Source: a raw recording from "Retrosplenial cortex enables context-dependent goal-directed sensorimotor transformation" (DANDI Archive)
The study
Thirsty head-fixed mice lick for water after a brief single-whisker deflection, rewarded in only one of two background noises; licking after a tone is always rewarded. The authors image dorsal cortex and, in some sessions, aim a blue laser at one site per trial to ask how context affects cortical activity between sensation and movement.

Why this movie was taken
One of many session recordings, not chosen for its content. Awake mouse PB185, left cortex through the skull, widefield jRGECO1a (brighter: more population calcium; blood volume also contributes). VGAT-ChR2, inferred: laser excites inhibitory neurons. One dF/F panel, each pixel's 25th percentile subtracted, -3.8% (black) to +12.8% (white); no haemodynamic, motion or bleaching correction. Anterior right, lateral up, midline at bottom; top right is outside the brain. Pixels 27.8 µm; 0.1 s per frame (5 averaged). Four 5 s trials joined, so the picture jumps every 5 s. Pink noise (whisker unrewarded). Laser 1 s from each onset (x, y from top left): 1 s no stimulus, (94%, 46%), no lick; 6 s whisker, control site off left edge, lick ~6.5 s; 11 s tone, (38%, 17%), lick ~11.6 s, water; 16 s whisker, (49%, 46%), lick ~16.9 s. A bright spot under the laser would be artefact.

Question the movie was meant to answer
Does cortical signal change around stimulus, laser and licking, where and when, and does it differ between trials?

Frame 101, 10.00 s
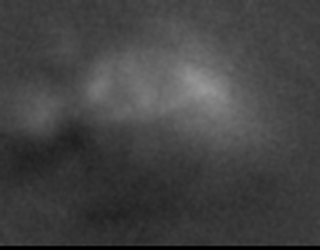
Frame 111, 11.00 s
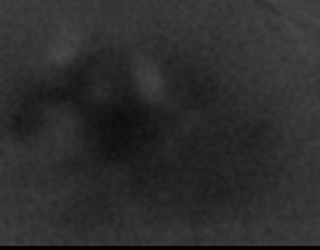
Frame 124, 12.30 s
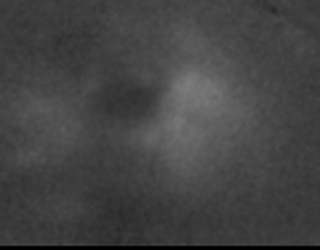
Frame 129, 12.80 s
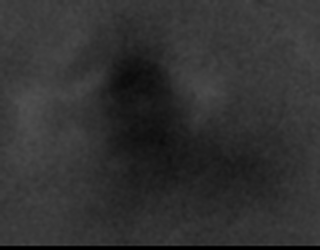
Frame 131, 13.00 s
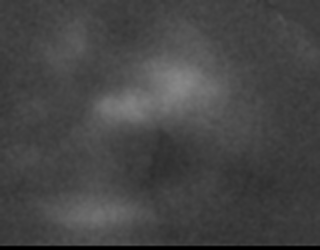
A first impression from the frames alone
The rewarded lick has neither the cortical nor the movement signature of the unrewarded licks. Seen: around the scored lick (11.6 s) and water, central and tongue/jaw cortex is at or below the display floor and still deeply low at 11.9 s, and the skull edge is almost invisible. Around both unrewarded licks the edge is sharp and frontal or limb cortex is high. Known: licking and tongue contact normally engage orofacial cortex. Inference: the notes propose subcortical licking. Other options are a small or falsely detected lick, delayed drinking, tongue/jaw cortex suppressed by spread of VGAT inhibition, or unrewarded licks accompanied by larger body movements.

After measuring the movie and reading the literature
One tone lick during a dip in cortical signal
In one rewarded trial, the mouse's recorded lick fell inside a dip in cortical signal lasting most of a second, with almost no head movement; the silencing laser and a quiet brain state are the likeliest causes, but one trial cannot separate them.

The contrast is real in 1 of 1 rewarded lick against 2 of 2 unrewarded licks in one mouse; its cause is untested, because laser-off tone licks, the lick trace and face video are not available.

Seen. Around the lick scored at 11.6 s, whisker and tongue/jaw cortex lie at or near the display floor, and tongue/jaw S1 is still -3.3% at 11.9 s. Against the previous second, tongue/jaw S1 falls 5.1% while it rises in both whisker-lick trials. That second contained bright waves; from 10.8-10.9 s, when signal had already dropped, the further fall is about 2%, clipped. Skull-edge motion is at reference level (0.99) but three times reference in the whisker-lick trials; a more sensitive measure is flat at the lick with tiny shifts before and after it.

Edge motion does not mark licking. It starts 0.4 and 0.8 s before the two unrewarded licks and lasts seconds in a trial with no scored lick. Whisker stimuli do not always evoke it (ratios 0.99-1.37 in three other trials). Body movement accompanying those two trials is the likely reason they look different. A rewarded lick in a tdTomato mouse did come with edge movement.

The laser is the leading but incomplete explanation of the dip. Whisker S1 fell more than 3% in 3 of 3 trials with posterior-lateral laser sites and 0 of 13 others, and here the rise at laser offset exceeds any non-laser step in the movie. The paper reports widespread decrease when whisker S1 is inhibited, absent without ChR2. But the tongue/jaw fall beyond 3% is 1 of 16 trials, this one; whisker S1 fell modestly in 7 of 8 off-brain laser trials; tongue/jaw S1 is 2.6 mm from the laser, beyond published direct silencing of about 1 mm; offset rises also occur elsewhere; and one of three posterior-lateral trials had none. The decline began before the tone in a fluctuating cortex, so a low-arousal pause may carry much of the tongue/jaw part. The one laser-off tone in this mouse was followed by activation.

A tone lick under such conditions is not startling: whisker S1 inactivation leaves tone licks at 94% and left tongue/jaw M1 inactivation leaves 43%. The 12.1-12.5 s rise may be rebound, delayed drinking or both. A subcortical lick remains possible and unproven. Nearest known result is the source paper itself; only the single lick within the dip is left.

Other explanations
Spontaneous low-arousal pause. For: decline from 10.8 s; large fast fluctuations before the tone (tjS1 frame-difference SD 2.2 v 0.5-0.9 in trials 1-2); fluctuations in another session; brief dip at 14.2-14.3 s. Against: lowest 0.8 s window starting outside 10-12 s is -1.4 v -2.9; trial 4 had a similarly fluctuating pre-period (2.6) yet activated. About 35% alone for tongue/jaw; likely contributes.
Tone-evoked suppression. Against: the only laser-off tone in this mouse (1 of 1, another session, no lick scored) was followed by tjS1 rising from about 2-3 to 6, and the paper describes progression to orofacial activation. About 10%.
False or trivial contact, or delayed drinking at 12.1-12.5 s. For: no edge motion at 11.6 s, tiny motion with tjS1 rise later. Against: a piezo event was scored; the tongue need not move the head; rise also expected as rebound. About 20%, separate from the dip's cause.
Lick driven outside the imaged cortex. Compatible; the spout is on the right, so imaged left cortex is contralateral; right hemisphere and deep activity are unseen. About 10-15%.
Blood, bleaching, display. Floor clips depth and baseline subtraction shifts levels. In the tdTomato mouse non-calcium dips of about 1-2.5% occur around licks. The 0.3 s recovery is fast for blood. About 5% as main cause.

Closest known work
Nearest: PMC13313688 (source, passages opened): same preparation, widespread decrease under wS1 silencing; whisker-trial averages. Left as new: only that 1 scored tone lick fell within such a dip.
PMC6892606 (passages opened): VGAT photoinhibition spreads beyond the light (resolution about 1 mm) and rebounds at offset; the distance here is larger.
PMC6859494 (passages opened): tone licks unchanged by wS1 inactivation (94% to 94%), reduced but not abolished by left tjM1 inactivation (87% to 43%); no imaged dip.
PMC8285666 (passages opened): orofacial suppression after a whisker cue goes with withholding licks; delay activity largely movement-related.
PMC7758730 (passages opened): stronger low-frequency fluctuations before misses, and reward desynchronizes; a rewarded lick in a fluctuating state would go against that trend.
PMC8324299 (abstract only): widespread movement-related cortical activity.

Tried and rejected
Edge sharpness alone was insensitive; the edge-motion component found the known large movements and tiny ones. Midline spot and vein contrast were not usable. Lick-rate motion cannot be resolved at 10 frames/s. The earlier claim that direct laser spread accounts for the whole dip was narrowed after the 16-trial test, as was 'decline already present at 11.0 s': the 11.0 s frame lies within the laser, and the true pre-tone decline starts at 10.8 s. 'Whisker-evoked movement' was narrowed to movement preceding those two licks, because edge ratios in other movies' whisker trials were 0.99, 1.13 and 1.37. The sole other rewarded lick (tdTomato mouse) comes with edge movement. Literature searches found no direct match. Projection, averaging, excerpting: averaging 5 frames blurs events below 0.1 s but cannot make a 0.7 s dip; splicing every 5 s does not fall at 11-12 s; percentile subtraction and clipping alter depth and cross-trial comparison, and choosing four trials could make this contrast look typical.

